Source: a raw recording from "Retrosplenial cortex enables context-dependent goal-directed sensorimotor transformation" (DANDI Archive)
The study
Thirsty head-fixed mice learn to lick for water within 1 s of a 3 ms deflection of one whisker, but only while one of two background noises plays (they alternate every 20 trials). Licking after a 10 ms tone is always rewarded. The study asks how context changes cortical activity flow from sensation to movement.

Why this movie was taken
One of many sessions, not chosen for what it shows; it may be uneventful. Awake mouse RD049, left dorsal cortex through cleared skull, widefield; single cells not resolved. GCaMP6f in layer 2/3 excitatory neurons (line inferred): brighter means more population calcium, though blood volume also alters brightness (uncorrected). One dF/F panel, black -2.5%, white +6.3%, relative to each pixel's 25th percentile. Anterior right, lateral up, midline at bottom; top right corner is outside the brain and can flicker. 0.15 s per frame (15 raw frames averaged), 0-29.85 s; pixels 27.8 µm. Brown noise (whisker unrewarded). Whisker deflections 2.9, 11.0, 19.7 s (first licks ~3.6, 11.5, 20.5 s, no water); tone 28.3 s (lick ~29.0 s, water). Other movements unlisted. Approximate positions (x from left, y from top, %): whisker S1 (36,42), whisker S2 (34,26), auditory (26,18), tongue/jaw S1 (61,41), tongue/jaw M1 (74,52), anterolateral motor (80,66), whisker M1/M2 (70,81), retrosplenial (43,90).

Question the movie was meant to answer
Does cortical brightness change around whisker, tone and licking events in this context, and if so where and when?

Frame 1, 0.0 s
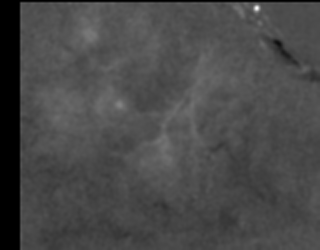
The dorsal cortex of this awake mouse is close to its resting level, with weak, patchy spontaneous activity before any stimulus. Layer 2/3 excitatory neurons carry GCaMP6f, so each patch reports calcium entry summed over many spiking cells and their processes.

A whisker deflection normally reaches whisker S1 through brainstem and thalamus, then spreads within tens of milliseconds to whisker S2 and whisker motor cortex. Licking engages tongue/jaw sensory and motor areas and anterolateral motor cortex. At 0.15 s per frame, these early steps will largely merge. Brown noise marks whisker licks as unrewarded, yet the mouse will lick after all three deflections, so the session tests which areas respond when touch leads to an unrewarded lick, compared with a rewarded tone.

For now, small populations in or near whisker S1 and the auditory area sit roughly 1-2% above baseline, with fainter elevation in posterior lateral cortex and in a medial parietal patch, probably limb or trunk somatosensory cortex. Tongue/jaw and frontal motor areas are near baseline, and retrosplenial cortex is no higher, giving no sign of a widespread movement-related state. Branching surface vessels stand out slightly, probably through blood-volume change or slight brain motion, so faint signals cannot be assigned to neurons alone.

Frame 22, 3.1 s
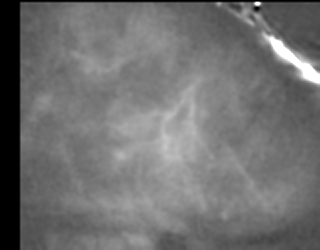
Whisker S1 and S2 probably respond first to the 2.9 s deflection, then within about 0.3 s much of the dorsal cortex becomes active, still before the first lick at about 3.6 s. Between 3.0 and 3.15 s the largest rises in view lie in whisker S1 and beside S2, about 1.5%, against about 0.5% in limb cortex, which matches the early S1 and S2 pair known for single-whisker touch (PMC8285666). The brain edge has not yet flared, so displacement explains this step poorly, although orofacial and posterior cortex rise a little too.

By 3.15 s limb somatosensory cortex, just anteromedial to whisker S1, has climbed to nearly 4% and overtakes both. Auditory, whisker motor and medial cortex reach about 2%. Touch input has probably merged with arousal or an unlisted movement. The edge flares now, so some of the broad rise may be displacement.

Spontaneous activity came first. The medial parietal patch grew to a peak near 1.2 s and faded by 1.8 s. Whisker S1 and whisker M1/M2 showed small patches at 2.4-2.6 s, before the stimulus, so one such rise in S1 is suggestive of touch, not proof.

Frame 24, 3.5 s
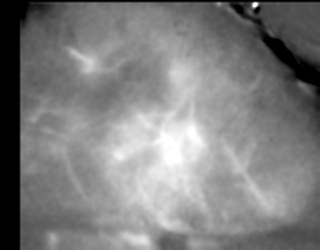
Limb and trunk somatosensory cortex now dominates, which fits a body movement or postural adjustment beginning before the first lick at about 3.6 s. Its neurons fire strongly enough to raise population calcium from about 1.5% at 3.0 s through nearly 4% to about 6% by 3.3 s, with small parts beyond the display limit. Activity then widens into medial parietal cortex, and a separate lateral patch appears at 3.5 s, perhaps orofacial S1 or anterior S2.

Whisker S1 and S2 have already levelled off near 2-2.5%, so their early rise does not grow with the limb surge. Touch alone therefore explains this pattern poorly: sensory feedback from moving limbs, with motor and arousal input, is more likely. Tongue/jaw S1 shares the rise, to nearly 4%, while tongue/jaw motor, anterolateral motor and whisker motor areas reach only 2.5-3%, so no distinct licking command stands out.

The brain edge flips from bright to dark and vessels sharpen, indicating motion that probably exaggerates fine detail. A calcium-insensitive control mouse shows no limb surge around its licks but does brighten by 1-4% along the midline and frontal cortex, so the limb rise is probably neuronal while the midline and frontal rises may not be.

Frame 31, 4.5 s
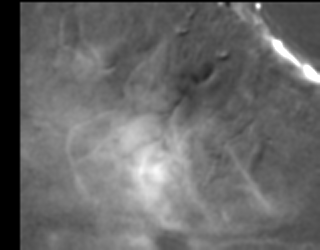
Limb and trunk somatosensory cortex fires in a second surge just after the first lick (about 3.6 s), then quiets, so the movement probably came in two bouts. Its calcium eases slightly at 3.6 s, passes the display limit over a wider area at 3.9 s, and falls through 4.2-4.5 s as firing drops and GCaMP6f releases calcium.

The remaining activity centres farther posteromedially, probably in hindlimb or trunk cortex, with a weaker patch at the anteromedial border of whisker S1. Different body parts may have moved in sequence, though slower decay there would look similar.

Tongue/jaw sensory and motor areas and anterolateral motor cortex show no distinct peak around the lick and return to near baseline by 4.5 s. A local licking signal may be hidden by the broader response. Lateral cortex beside a vessel dips below baseline; blood volume or motion could explain this, since the brain edge reverses contrast between 3.9 and 4.2 s, so I would not call it inhibition.

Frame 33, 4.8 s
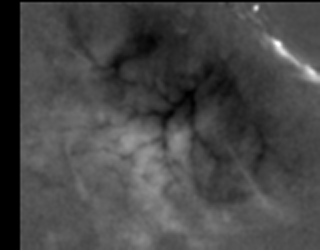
Blood is now probably filling the lateral and somatosensory cortex, about 1.5 s after the limb and trunk area began its surge. Between 4.5 and 4.8 s a branching tree of surface vessels darkens to about the -2.5% floor, with lateral tissue around it dipping below baseline. The tree enters from the lateral side and divides toward the active cortex, as middle cerebral artery branches do, so these are probably dilating arteries. Active neurons and astrocytes relax arterial muscle, and the added haemoglobin absorbs excitation and emitted light; in other cortical imaging this follows activity by about 1-2 s.

Limb and trunk neurons are also quieting: their peak drops from near 6% to about 2%, faster than most surrounding tissue, consistent with GCaMP6f releasing calcium. Rising absorption contributes, so the fall overstates the loss of firing.

The lateral dip at 4.5 s now looks more like early blood-volume change than motion. Whisker S1 and S2 lie within this shadow, so their low signal is not evidence of inhibition.

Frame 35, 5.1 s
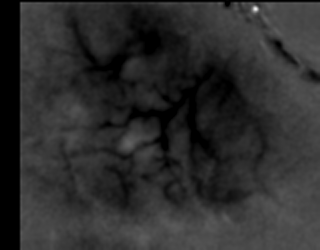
Arterial dilation is probably still growing and now outweighs the fading calcium signal across somatosensory cortex. Between 4.8 and 5.1 s the lateral vessel tree reaches the display floor over a wider width, and finer branches emerge toward medial parietal and frontal cortex. Lateral trunks darkened before these branches, but this need not show dilation travelling downstream: in awake mice dilation spreads from arterioles back to upstream pial arteries (PMC7481125), smaller vessels absorb less, and declining calcium fluorescence may have masked them. The brain edge reverses contrast again, so motion may sharpen some outlines, yet the steady darkening of the same tree favours blood volume.

Limb and trunk neurons lose most of their remaining signal, fastest by 5.0 s. The anterior patch between two branches falls from about 2% to about 1% below baseline, while a patch medial to whisker S1 keeps only about 0.5% at its centre. That patch may hold a longer-firing population, or simply tissue less shadowed between vessels. Licking areas show no new rise.

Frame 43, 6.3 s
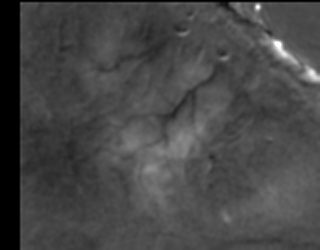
Limb and trunk somatosensory neurons probably become active again by 6.2 s, most likely with a spontaneous movement, since no whisker, tone or listed lick falls here. Their area jumps from about 2% below baseline at 5.8 s to about 1-2% above it, then the rise extends by 6.3 s into a more medial patch, perhaps hindlimb or trunk cortex. Whisker S1 only returns to baseline. A weaker, diffuse rise lies in or near whisker M1/M2. The brain edge flips to bright and small vessels form crescents, so brain displacement contributes.

Before this, increased blood volume reaches its greatest effect at 5.4-5.6 s, about 1.5 s after the calcium peak, when a fifth of the field sits at the display floor. Somatosensory cortex stays near that floor until about 5.9 s, then brightens by about 2% in 0.3 s, too broadly for limb activity alone. Calcium-insensitive tissue in a control mouse clears a similar shadow almost as fast, so falling blood volume probably adds to this rebound. The artery-like tree stays darker than its surroundings at 6.3 s, as expected if the vessels are still relaxing toward rest.

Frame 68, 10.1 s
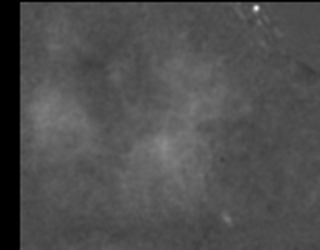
The cortex settles into spontaneous activity: separate populations take turns firing, with no whisker, tone or listed lick in this interval. The dark vessel tree loses its contrast with nearby tissue gradually, nearly gone by 6.9 s, as blood volume recovers. By 7.4-7.5 s whisker S1 and the limb-trunk cortex beside it dip about 1% below baseline, through reduced firing, lingering blood volume, or both.

Then, at 7.95 s, the whisker network fires on its own. A sharp band running from S2 to whisker S1 rises by up to 2% within one frame to about 2.7%, together with patches in frontal motor cortex and near whisker M1/M2, and dims by 8.1 s. The brain edge is quiet, so displacement is unlikely; spontaneous firing or self-generated whisking could drive it. Whisker S1 can therefore produce a touch-like burst without a deflection.

Orofacial and posterior, probably visual, cortex rise to about 2% by 9.0 s, limb cortex to nearly 3% at 9.2-9.3 s, then patches near S2 and whisker M1/M2 at 9.45 s. This resembles spontaneous waves in quiet wakefulness, though small unlisted movements could contribute. By 10.1 s limb cortex still holds about 2% and posterior cortex just over 1%, so the 11.0 s deflection will meet an already fluctuating cortex.

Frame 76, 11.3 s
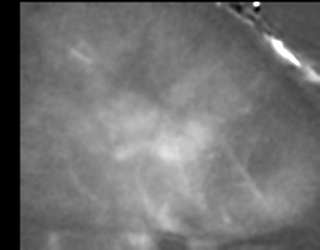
Whisker S1 probably answers the 11.0 s deflection directly, just as a wider, movement-like state begins. At 10.8-11.0 s it lies below 1%; by 11.1 s its population calcium is about 2.5% and among the strongest in view, with a second patch in the whisker S2-auditory region. That pairing fits thalamic input reaching linked whisker areas, and resembles the early step after the first deflection. Two cautions apply: the same S1-S2 band fired without touch at 7.95 s, and the brain edge already flares at 11.1 s, so movement has started within the same frame.

By 11.3 s, still before the first lick at about 11.5 s, limb cortex overtakes whisker S1, reaching roughly 5% against 3%, with nearly 4% at S1's medial border. Activity also rises beside tongue/jaw S1. Movement preparation, body or whisker movement and arousal could all drive this spread. Frontal cortex anterior to whisker M1/M2 and the strip near retrosplenial cortex brighten by about 2% as well, but a calcium-insensitive control mouse brightens in the same places around licks, so displacement or blood could explain them.

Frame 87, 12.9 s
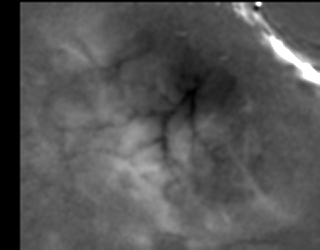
Limb somatosensory cortex takes over around the first lick (about 11.5 s), and its activity then travels posteromedially, probably as the mouse moves forelimb, then hindlimb or trunk. Probable forelimb cortex reaches nearly 6% at 11.4 s, eases to about 4.6% by 11.7 s and peaks again near 6% at 12.0 s, so, as after the first deflection, there are probably two bouts. Whisker S1 has dropped to about 1.5% by 11.6 s. A lateral patch, perhaps orofacial S1 or anterior S2, peaks near 2.7% at 11.8 s. The limb focus shifts to a compact posteromedial patch that reaches the display limit at 12.3 s, then falls through about 4.6% at 12.6 s and 3% at 12.9 s. The forelimb focus falls while the posteromedial one rises, so slower decay alone cannot explain the shift. The repeat suggests a lick-associated movement; tongue/jaw and anterolateral motor areas again show no distinct peak.

The lateral artery-like trunk darkens from 12.3-12.6 s, and its branches by 12.9 s, over 1 s after the surge began. The brain edge stays bright meanwhile, so dilation with increased blood volume is likely.

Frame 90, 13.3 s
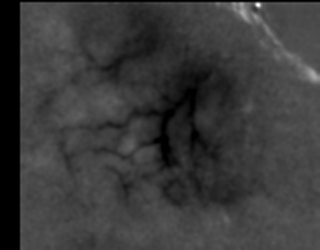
Blood volume is probably rising along the middle cerebral artery tree as limb and trunk neurons quiet, repeating the sequence after the first lick. The lateral trunks, already dark at 12.9 s, reach the display floor over a greater width by 13.2 s. Branches toward whisker S1, the posterior cortex and the medial parietal cortex then become distinct, and a separate branch near whisker S2 and the auditory area darkens too. The brain edge loses most of its brightness meanwhile, so increasing displacement is unlikely to drive the darkening; dilation about 1.5-2 s after the surge began fits better, close to the 1.3-2 s peak measured in awake pial arteries (PMC7481125).

The posteromedial band falls from about 2-3% to near baseline, fastest between 13.1 and 13.2 s. This probably combines reduced firing, GCaMP6f releasing calcium and added haemoglobin absorption. As at 5.1 s, a patch medial to whisker S1 keeps about 0.6% at its centre, while the anterior patch between two branches sinks about 1% below baseline. This recurrence suggests that vessel layout shapes which signal appears to persist.

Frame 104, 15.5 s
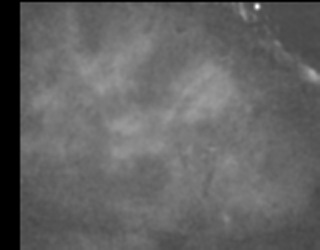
Blood volume eases over about a second, then cortical neurons return to spontaneous firing. The artery-like tree is still dark at 13.7 s, has lost about half its contrast by 14.1 s, its lateral trunks more completely than its medial ends, and is nearly gone by 14.6 s. The brain edge has been steady since about 13.3 s, so this gradual clearing is better explained by arteries relaxing than by motion.

A diffuse trough, about 1% below baseline, outlasts the trunks in limb-trunk cortex, the focus of the earlier surge, and in posterior cortex. A calcium-insensitive control mouse shows a similar medial shadow outlasting its larger branches, so lingering capillary or venous blood could explain the limb-trunk part; reduced firing may add to it. It fills gradually and is near baseline by 15.2 s.

Orofacial cortex at and lateral to tongue/jaw S1 brightens from 14.4 s, with a posterolateral patch, in or near auditory cortex, by 14.7 s. By 15.5 s the S2-auditory region and a band medial to whisker S1 join, at roughly 2-2.5%. No listed event falls here, so spontaneous activity or unlisted facial movement is likely: orofacial activity is not specific to task licks.

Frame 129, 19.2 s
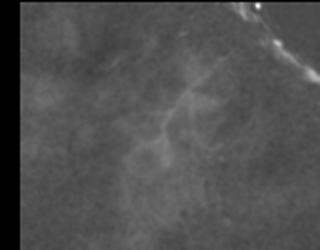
Spontaneous firing continues in small populations, most strongly next to whisker S1, with no listed event. At 15.75 s a compact patch at the posteromedial border of whisker S1, perhaps medial barrel or parietal cortex, reaches nearly 4%, with whisker S1 close to 3%. The compact patch is seen again at 16.2 s and, with S2, at 17.9 s, while a small S1 patch near 1.8% appears at 17.4 s. None follows a deflection, so activity in or beside S1 does not by itself mark touch. The brain edge stays steady, which argues against displacement.

Orofacial and S2-auditory activity fades by 16.1-16.6 s and anterior somatosensory cortex returns to baseline. The far posterolateral corner, in or beyond auditory cortex, fires on its own to nearly 3% at 17.1 s. Posterolateral, probably visual, cortex reaches about 1-2% at 17.4 s, with a medial band near retrosplenial cortex lasting to 18.0 s. Most of these fade by 18.6 s, as expected of quiet wakefulness.

The artery-like tree, dark at 13.7 s, becomes slightly brighter than nearby tissue from 17.4 s. It was equally bright in quiet periods before the first two deflections, so these arteries have probably just returned to resting width. By 19.2 s the brain edge begins to flare, so a small movement could precede the 19.7 s deflection.

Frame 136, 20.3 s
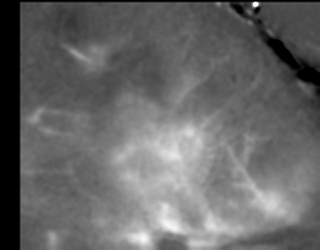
Limb and trunk somatosensory neurons fire before the 19.7 s deflection, so touch arrives in an already active cortex. Their calcium rises at 19.4 s, peaks near 4% at 19.5 s, then falls to about 2.5% by 19.8 s. The brain edge flares with it, so a small unlisted movement is likely.

Whisker S1 and S2 show almost no added rise over the first 0.25 s after touch, unlike the steps at 3.0 and 11.1 s; a response may be missing, or hidden by the falling limb signal. A broader surge begins by 20.0 s, about 0.3 s after touch and well before the first lick (about 20.5 s). Neurons along the medial border of whisker S1 reach about 4% first, then probable forelimb cortex reaches nearly 5% at 20.1-20.3 s. An orofacial patch beside tongue/jaw S1 peaks briefly at 20.1 s. Movement preparation, movement and arousal could all contribute.

Frontal cortex anterior to whisker M1/M2 and patches near retrosplenial cortex also brighten, to over 3%, as the brain edge reverses contrast. A calcium-insensitive control mouse brightens by a similar amount in both places around licks, so this part is probably displacement or blood to a large extent and cannot be read as calcium.

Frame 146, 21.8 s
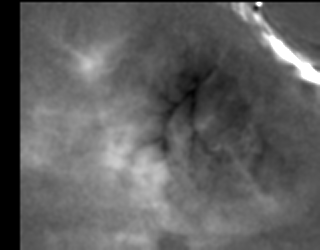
Orofacial somatosensory neurons become active around the first lick (about 20.5 s), while limb cortex pauses and then fires again. Limb calcium starts to fall by 20.4 s, just before the lick, and drops from about 5% to 1-2% by 20.6 s as a compact patch lateral to tongue/jaw S1, perhaps orofacial S1 or anterior S2, rises and holds until 21.2 s at about 3%. A similar patch accompanied the earlier licks, so it is a candidate for a local lick-related signal, probably feedback from mouth or face, though it is not lick-specific.

By 21.0 s limb neurons surge again at an anterior and a posteromedial focus; the posteromedial one persists past 21.5 s near 5%, with activity beside it at the posteromedial border of whisker S1, repeating the probable forelimb-to-hindlimb or trunk sequence. The bright frontal and midline patches last as long as the brain edge is displaced and resemble those of a calcium-insensitive control mouse, so I would not assign them to neurons.

Arterial dilation probably follows: the lateral trunk begins darkening at about 21.4 s, and by 21.8 s the tree and anterior somatosensory tissue are dark. The brain edge flips by 21.3 s, before most of this darkening, so motion alone explains it poorly.

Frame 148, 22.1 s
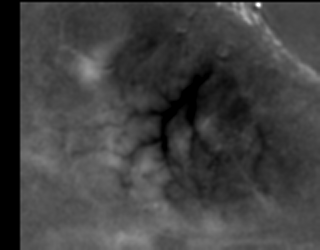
Blood volume probably keeps rising through the middle cerebral artery tree as limb and trunk neurons quiet, the third such sequence after a lick-associated surge. The trunks reach the display floor over a greater width by 21.9 s while the brain edge stays bright. By 22.1 s they are wider still, and fine branches emerge across whisker S1 and toward posterior parietal cortex. The edge loses its brightness in this last step, so motion or focus may sharpen those branches, but the earlier widening favours arterial dilation.

The posteromedial limb-trunk band fades from nearly 4% to about 0.5-1%, through falling calcium plus haemoglobin absorption. Orofacial and lateral cortex dip below baseline inside the shadow, which is not evidence of inhibition.

A compact patch in or near auditory cortex holds near 3.5% at 21.9 s while its surroundings darken, then halves to about 2% by 22.1 s. Its neurons may fall silent later than their neighbours, but it lies on a vessel that also brightens when the brain shifts, so local blood volume or displacement could contribute.

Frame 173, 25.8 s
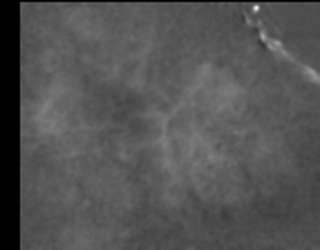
The arterial response recedes, then brightness across much of dorsal cortex briefly rises together. The lateral trunks narrow by 22.6 s while branches in limb-trunk cortex stay dark; by 23.3 s only those medial ends stand out, and by 24.0 s the tree has nearly gone. Its contrast fades steadily over about 1.5 s although the brain edge jumps once at 22.4 s and then stays steadily bright, so falling blood volume explains the clearing better than displacement. A diffuse limb-trunk trough again outlasts the arteries, as in a calcium-insensitive control mouse, probably through lingering capillary or venous blood, with reduced firing possible.

Between 24.0 and 24.6 s a broad rise to about 1.5-2.4% fills this trough, strongest near S2-auditory cortex but including limb and orofacial cortex. No listed event falls here, so an arousal fluctuation, spontaneous wave or unlisted movement could make neurons fire. However, the control mouse also overshoots by about 2% across the cortex after one trough, so part of this may be blood volume falling below its usual level. Posterior, probably visual, cortex peaks slightly later, near 2.5% at 25.05 s, and outlasts the rest. By 25.8 s whisker S1 is near baseline, a weak orofacial patch remains, and the arteries are again slightly brighter than nearby tissue, as at rest.

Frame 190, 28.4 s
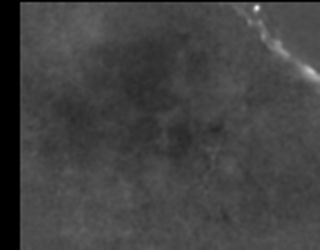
Limb-trunk cortex fires in another brief unlisted event, then much of somatosensory cortex falls quiet, so the 28.3 s tone arrives during a slight trough rather than in an active state.

Posterolateral neurons brighten first, at 26.7-27.0 s, in probable visual cortex and then to about 2% in or near auditory cortex, well before any tone. By 27.3-27.6 s activity peaks near 3% in limb-trunk cortex medial to whisker S1, while frontal cortex stays low. The brain edge flares as this begins, so a small body movement is likely. By 27.9 s most of this calcium signal has gone, and by 28.4 s whisker S1, S2 and posterior cortex lie about 0.5% below baseline. The artery-like tree, slightly bright at 26.3-26.7 s, loses that contrast but does not turn dark as it did after licks, so reduced firing or diffuse capillary blood fits better than strong arterial dilation.

In the frame starting about 0.1 s after the tone, the posterolateral auditory region is almost the only one rising, by about 0.3-0.7%, as the rest of the cortex stays low. That fits the start of a sound response, but spontaneous rises there have been as large, so one weak step cannot be assigned to the tone.

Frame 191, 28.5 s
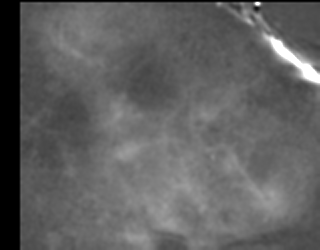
The tone at 28.3 s is followed within about 0.2 s by a broad rise across dorsal cortex, before any lick (about 29.0 s) or water. Layer 2/3 populations in limb-trunk and medial parietal cortex climb in one frame from near or slightly below baseline to about 1.5-2.5%.

Auditory cortex reaches about 1.5%. It began to rise slightly one frame earlier but does not stand out now, so a sound response may be merged with arousal, movement preparation or an early movement. In another recording from this mouse a tone raised auditory cortex by 2-3% in its first frame, so a clear response is possible in this preparation and is weak here. Whisker S1 and a stronger patch just medial to it also brighten by over 2% without a deflection, which weakens any reading of the earlier S1 rises as pure touch. Parts of orofacial and posterior cortex remain near baseline.

The resemblance to the early pre-lick spread after whisker deflections suggests a shared response state. The brain edge flares sharply, and the rises near retrosplenial cortex and anterior to whisker M1/M2 lie where a calcium-insensitive control mouse also brightens, so displacement or blood probably adds to them and to the thin streaks.

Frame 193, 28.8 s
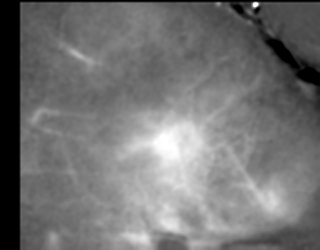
Probable forelimb somatosensory cortex now takes over, still before the tone-evoked lick at about 29.0 s and before any water, so reward cannot drive this surge. Layer 2/3 calcium first builds as a band along the medial border of whisker S1, to about 4% at 28.7 s. By 28.8 s the focus has moved anteriorly into a compact patch near the 6.3% display limit, while the band's posterior end dims slightly.

This resembles the early limb surge around the whisker-evoked licks, so the same body movement or its preparation probably follows either stimulus, whatever the reward rule. Auditory cortex stays near 1.5-2% apart from a vessel-like streak, and tongue/jaw and anterolateral motor areas rise only modestly, so neither sound nor a licking command stands out.

Frontal cortex anterior to whisker M1/M2 and patches near retrosplenial cortex also brighten, to roughly 3.5% on average, while the brain edge flips from bright to dark. Their spread does not prove activity: a calcium-insensitive control mouse shows rises of similar size in both places around each lick, and positive midline and frontal signals without calcium were reported in a comparable task (PMC8285666). The limb surge has no such counterpart in that control.

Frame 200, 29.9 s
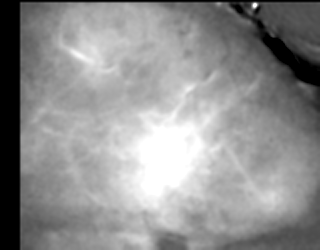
Limb and trunk somatosensory neurons ease around the rewarded lick (about 29.0 s), then fire much more strongly as the recording ends. Their forelimb focus falls from about 6% to 4.4% by 29.3 s, less than the pause at the third lick, while the more posteromedial focus climbs to about 5% at 29.4 s, so the forelimb-to-hindlimb or trunk shift partly recurs after the tone. A patch at the anterior side of tongue/jaw S1, rising since before the lick, stands out at 29.1 s near 3.3%, and may carry movement as well as feedback from tongue and jaw. A more lateral orofacial patch climbs to over 4% by 29.6 s.

Activity then becomes nearly cortex-wide. The limb focus passes the display limit at 29.7 s and widens sharply by 29.9 s, as whisker S1, S2, auditory, orofacial and frontal cortex reach roughly 3.5-4.5%. Water, continued licking, body movement and reward-related arousal could all contribute; one trial cannot separate them, and auditory cortex rises too late to be a simple tone response.

The brain edge stays dark, so displacement still adds to the frontal and midline signal and sharpens vessel streaks. No dark arterial tree appears, although the surge that began at 28.5-28.7 s is already over 1 s old and the recording stops near the usual delay.

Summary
In this mouse's dorsal cortex, touch or sound is followed within about 0.3 s by broad brightening, then by strong limb-trunk somatosensory calcium activity, probably tied to body movement. After the 2.9, 11.0 and 19.7 s deflections, the limb surge began before the first lick and shifted posteromedially after it (3.3-4.5, 11.3-12.6, 20.0-21.5 s). Whisker S1 and S2 led briefly at 3.0 s and stood out at 11.1 s, but not after the third deflection. The 28.3 s tone was followed by a similar rise at 28.5 s, before lick and water, then a near cortex-wide surge at 29.9 s.

About 1-1.5 s after each whisker-lick surge began, a middle cerebral artery-like tree darkened, seen fully at 5.1, 13.3 and 22.1 s. Dilation with more haemoglobin absorption probably explains most of this: its contrast fades over 1-2 s, and a calcium-insensitive control mouse shows similar shadows. Scattered spontaneous activity filled the intervals, including a sharp S2-S1 burst without touch at 7.95 s and larger unlisted rises near 6.2, 15.5, 24.6 and 27.5 s.

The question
Partly answered. Brightness clearly changes around all four stimuli: a broad rise before licking (3.1, 11.3, 20.3, 28.5 s), dominant limb-trunk cortex around licking (3.9, 11.4-12.3, 21.0, 29.9 s), and later darkening after the three whisker trials. Whisker S1 and S2 give touch candidates at 3.0 s, before the brain edge moves, and 11.1 s, yet the same band fires without touch. Auditory cortex shows at most a faint early rise after the tone. An orofacial patch near the lick (11.8, 20.7-21.2, 29.1-29.6 s) is the most local licking candidate; tongue/jaw motor and anterolateral motor areas never clearly lead. Frontal and midline rises around licks resemble those of the control and cannot be assigned to calcium. With 0.15 s frames, unlisted movements, no rewarded-whisker context and one tone trial, neither the full area order nor context effects can be established.

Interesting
First, limb cortex surges before licks to both touch and tone, then its focus moves from probable forelimb to hindlimb or trunk, clearly after whisker licks and partly after the tone. In another recording from this mouse a deflection without a lick gave no limb surge, while one with a lick did, which links it to responding rather than to touch. It could be a learned postural action or arousal. I am confident of the recurrence, less so of its cause. Paw and body video, more trials without licks and somatotopic mapping would test it.

Second, limb activity dips around the 20.5 s lick, and less at the 29.0 s lick, while orofacial cortex brightens, perhaps because body movement pauses as the mouth acts. My confidence is low, with two examples. Lick-aligned averages with jaw and paw tracking, recorded at full frame rate, would test it.

Third, arterial darkening reaches lateral trunks outside the limb focus, and a diffuse limb-trunk trough outlasts it (14.1-15.2, 24.0 s). Upstream spread of dilation, known in awake pial arteries (PMC7481125), followed by slower capillary or venous clearing could explain this. I am fairly confident of the vascular part, since the control shows a similar lingering shadow; reduced firing may add to the trough. Haemoglobin reflectance imaging, calcium-independent excitation and vessel-diameter measurements would separate them.

